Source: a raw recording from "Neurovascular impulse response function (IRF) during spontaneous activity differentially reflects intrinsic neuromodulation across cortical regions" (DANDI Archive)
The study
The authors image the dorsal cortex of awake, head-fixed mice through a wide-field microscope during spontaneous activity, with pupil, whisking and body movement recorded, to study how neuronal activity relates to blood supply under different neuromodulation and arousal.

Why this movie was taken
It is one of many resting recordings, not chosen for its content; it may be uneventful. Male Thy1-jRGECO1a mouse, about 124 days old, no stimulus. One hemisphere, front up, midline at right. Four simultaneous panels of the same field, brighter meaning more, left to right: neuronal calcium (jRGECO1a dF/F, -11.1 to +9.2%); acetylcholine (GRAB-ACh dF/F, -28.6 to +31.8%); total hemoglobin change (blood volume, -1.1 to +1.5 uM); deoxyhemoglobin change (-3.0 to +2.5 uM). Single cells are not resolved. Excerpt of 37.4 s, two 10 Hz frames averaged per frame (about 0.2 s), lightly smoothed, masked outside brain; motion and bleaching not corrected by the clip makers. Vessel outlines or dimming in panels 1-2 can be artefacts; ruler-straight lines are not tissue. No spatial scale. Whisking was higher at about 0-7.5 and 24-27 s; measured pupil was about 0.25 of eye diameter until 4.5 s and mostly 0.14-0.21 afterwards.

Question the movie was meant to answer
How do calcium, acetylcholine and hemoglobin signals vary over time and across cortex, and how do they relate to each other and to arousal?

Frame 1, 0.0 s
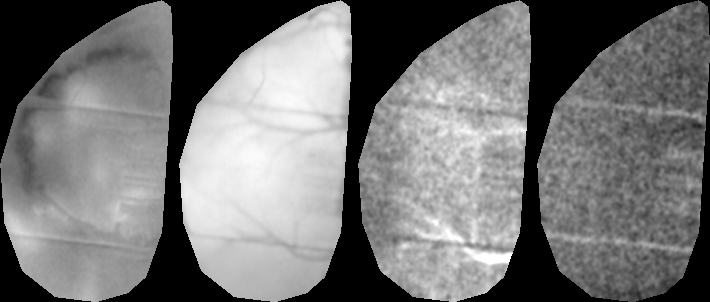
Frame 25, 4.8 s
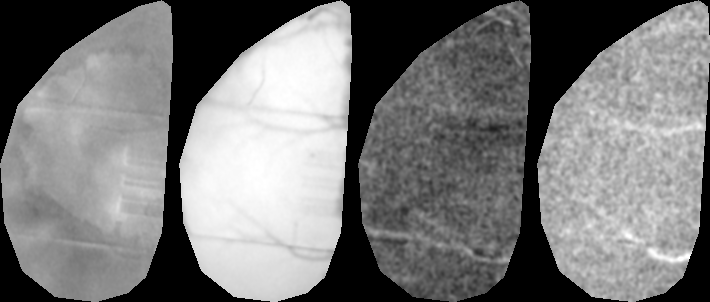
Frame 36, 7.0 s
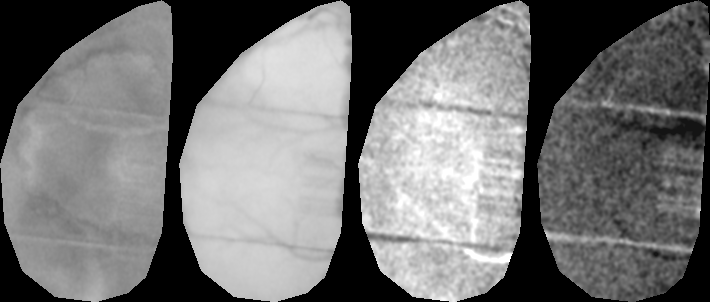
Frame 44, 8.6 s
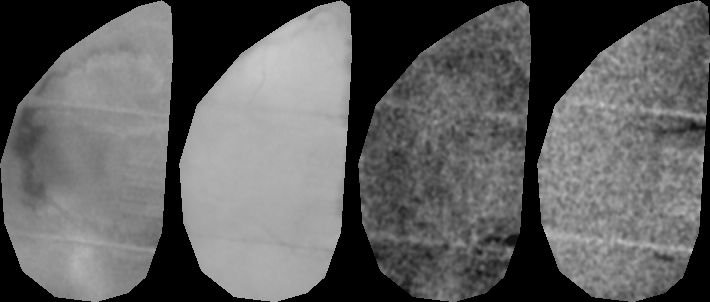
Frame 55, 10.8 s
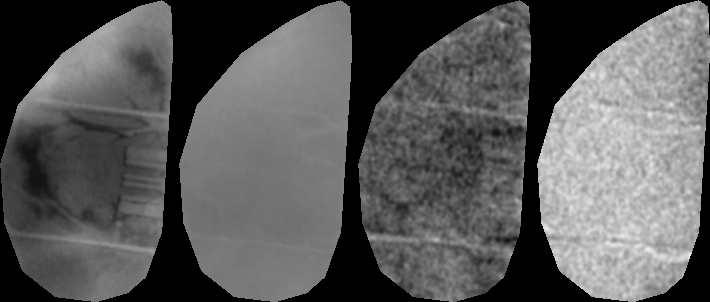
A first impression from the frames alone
Deoxyhemoglobin swings are larger and more uniform across cortex than blood-volume swings. Seen: the stated range for deoxyhemoglobin (-3.0 to +2.5 uM) is about twice that of total hemoglobin (-1.1 to +1.5 uM). When blood volume splits strongly between front and back (20.2, 28.8, 30.8 s), deoxyhemoglobin stays almost even. Established: in functional hyperaemia, total hemoglobin usually changes at least as much as deoxyhemoglobin, which falls where volume rises. Inference: a hemisphere-wide process, such as arterial oxygen saturation, breathing or global oxygen use, may dominate deoxyhemoglobin, or the spectral unmixing may mis-assign a global intensity change. Noise and the coarser display range hide some local contrast, so this needs the raw values.

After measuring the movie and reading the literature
Blood oxygen swings together; blood volume varies regionally
In six short recordings from four resting mice, oxygen-poor blood rose and fell over the imaged hemisphere as one, two to three times more than blood volume, while differences between regions were of similar size in both signals and mostly opposite in sign.

Limits first. The cause needs breathing, flow, arterial saturation and raw reflectance, none of which was available, and the behavioural test did not support an arousal cause in the main clip.

When cortex becomes active, vessels widen, volume (HbT) rises and deoxygenated haemoglobin (HbR) is washed out. The first reader saw HbR swing more than volume and look more even over the hemisphere.

The first half is right in 6 of 6 clips (4 mice): hemisphere-mean HbR varies 2.4-3.5 times more than HbT. The second half is partly a display effect. At the frames named, front minus back volume is +0.84 to +1.01 uM and HbR is -0.59 to -0.81 uM, a mirror image with r -0.81 and HbR 0.6 s later. The HbR panel has twice the display span. The reader's refutation criterion, a local mirror image after removing the mean, is met in the main clip. Elsewhere it is weaker: negative in 6 of 6 clips with eight tiles, but in 5 of 6 with front/back halves (other4 +0.17).

What remains is a difference of scale. Regional HbR and HbT differences are similar in size (ratio 0.76-1.16), while the hemisphere mean is 2.45-3.65 times richer in HbR, 6 of 6 clips, bootstrap lower bounds at least 1.94. It survives other tile numbers, noise correction, both frequency bands, removal of the fastest frames and both half clips, but its size varies from 1.44 to 6.77. A wrong red-light path length could inflate the absolute swing, but scales both modes. Blurring volume as red light might does not reduce regional variation enough. A lamp error would have to supply 59-73% of the swing. Vein-like pixels follow the swing more strongly in 6 of 6 clips, and foreign straight lines follow it half as much in the 4 clips that have them, as for HbT, in the slow band. Fast steps in other5 fail this test (line gain 0.80) and may be motion or light.

Inference, untested: a shared oxygenation change at nearly constant volume. Whisking accompanied a prompt HbR fall in 3 of 5 clips with traces, not significantly in the main one, where pupil even had the opposite sign. Breathing is a candidate because Zhang 2019 showed respiration-linked, cortex-wide oxygenation with vasodilation blocked (PMC6893036); faster flow would look the same.

The source paper could not be read; its record is silent. Global and local components are known for volume (PMC4922613). New here is only the measured HbR/HbT ratio by scale. Excerpts of 37 s, chosen for pupil variation in most clips, and one conversion pipeline limit how far it generalises.

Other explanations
1) Path-length scaling at 625 nm: may well inflate the absolute size (about 50%). Tripling it in a re-computation with approximate extinction values brings the global ratio to 0.89-1.36, but the local ratio falls too (0.30-0.39), so the scale difference stays. Under 5% as cause of the scale difference.
2) Uniform lamp or light error: argued against in the slow band by vein-high and line-low gains; lines exist in 4 clips only, so in other2 and other3 only the vein evidence applies. About 7% as main cause; more for fast steps in other5.
3) Lateral spread of red light flattening local HbR: blurring HbT with sigma 45 px (about 15% of hemisphere height) leaves 0.53-0.72 of its regional SD, while 0.27-0.41 would be needed. About 8% as main cause, can contribute.
4) Motion: dropping the 20% of frames with the fastest HbR change leaves ratio of ratios 2.63-4.29 with eight tiles. About 5%.
5) Cross-correction with the calcium channel: calcium and HbR correlate at zero lag -0.57 to -0.79 in five clips, against -0.34 in main, where the best lag is 1.6 s (-0.41). Not excluded; it bears mainly on the calcium panel.
6) Breathing, faster flow, or global oxygen use as origin of the shared signal: not separable here.

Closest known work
PMC6893036 (passages opened), Zhang 2019, nearest: locomotion raises oxygenation globally in awake mice, also in frontal cortex where volume does not rise; it persists with vasodilation blocked and follows respiration. Same: cortex-wide oxygenation not tied to volume. Left as new: the HbR/HbT ratio measured separately for the hemisphere mean and for regional differences in spontaneous data.
PMC4922613 (passages opened), Pisauro 2016: global and local haemodynamic components, the global one correlated with pupil. Same decomposition; green 530 nm light only, so volume, not oxygenation.
PMC8282088 (passages opened): tissue oxygen fluctuations largely non-neuronal; electrodes, no maps; no 1/f dynamics found in respiration rate at rest.
PMC10592480 (passages opened): same mouse line and similar imaging; analyses HbT, reports anterior-posterior decorrelation at rest; HbR not compared by scale in passages read.
PMC11685406 (passages opened): HbR connectivity maps noisier and less spatially coherent than HbT, the opposite direction, by optoacoustics.
PMC5003860 (passages opened): path lengths must be estimated; green isosbestic volume independent of them.
PMC5206542 (not available): Ma 2016, cited method.

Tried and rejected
HbR 'almost even' during front-back splits: rejected in the main clip. Path length, lateral red blur and uniform lamp error as sole cause: not supported. Noise: correction changes the eight-tile local ratio by at most 0.04. Tile number, frequency band, fast frames, half clips: the ratio of ratios stayed above 1 in every case, though it varied from 1.44 to 6.77. Arousal as cause in the main clip: not supported (whisking p 0.17, pupil p 0.22 with opposite sign). General front/back mirror: fails in other4. Raw reflectance recomputation and breathing comparison: not possible. One literature search was refused.
Processing: the clips are the authors' converted HbR and HbT, two frames averaged, lightly smoothed, 8-bit, 37 s of a longer run, one hemisphere. Smoothing and averaging act alike on both signals, and quantisation is about 0.02 uM. The split-half spread shows that the excerpt affects the size of the ratio. Excerpts were drawn from the half of the run with most pupil change, which could favour global swings (not stated for other4). A spectral conversion error common to all clips could alter absolute size in all of them.

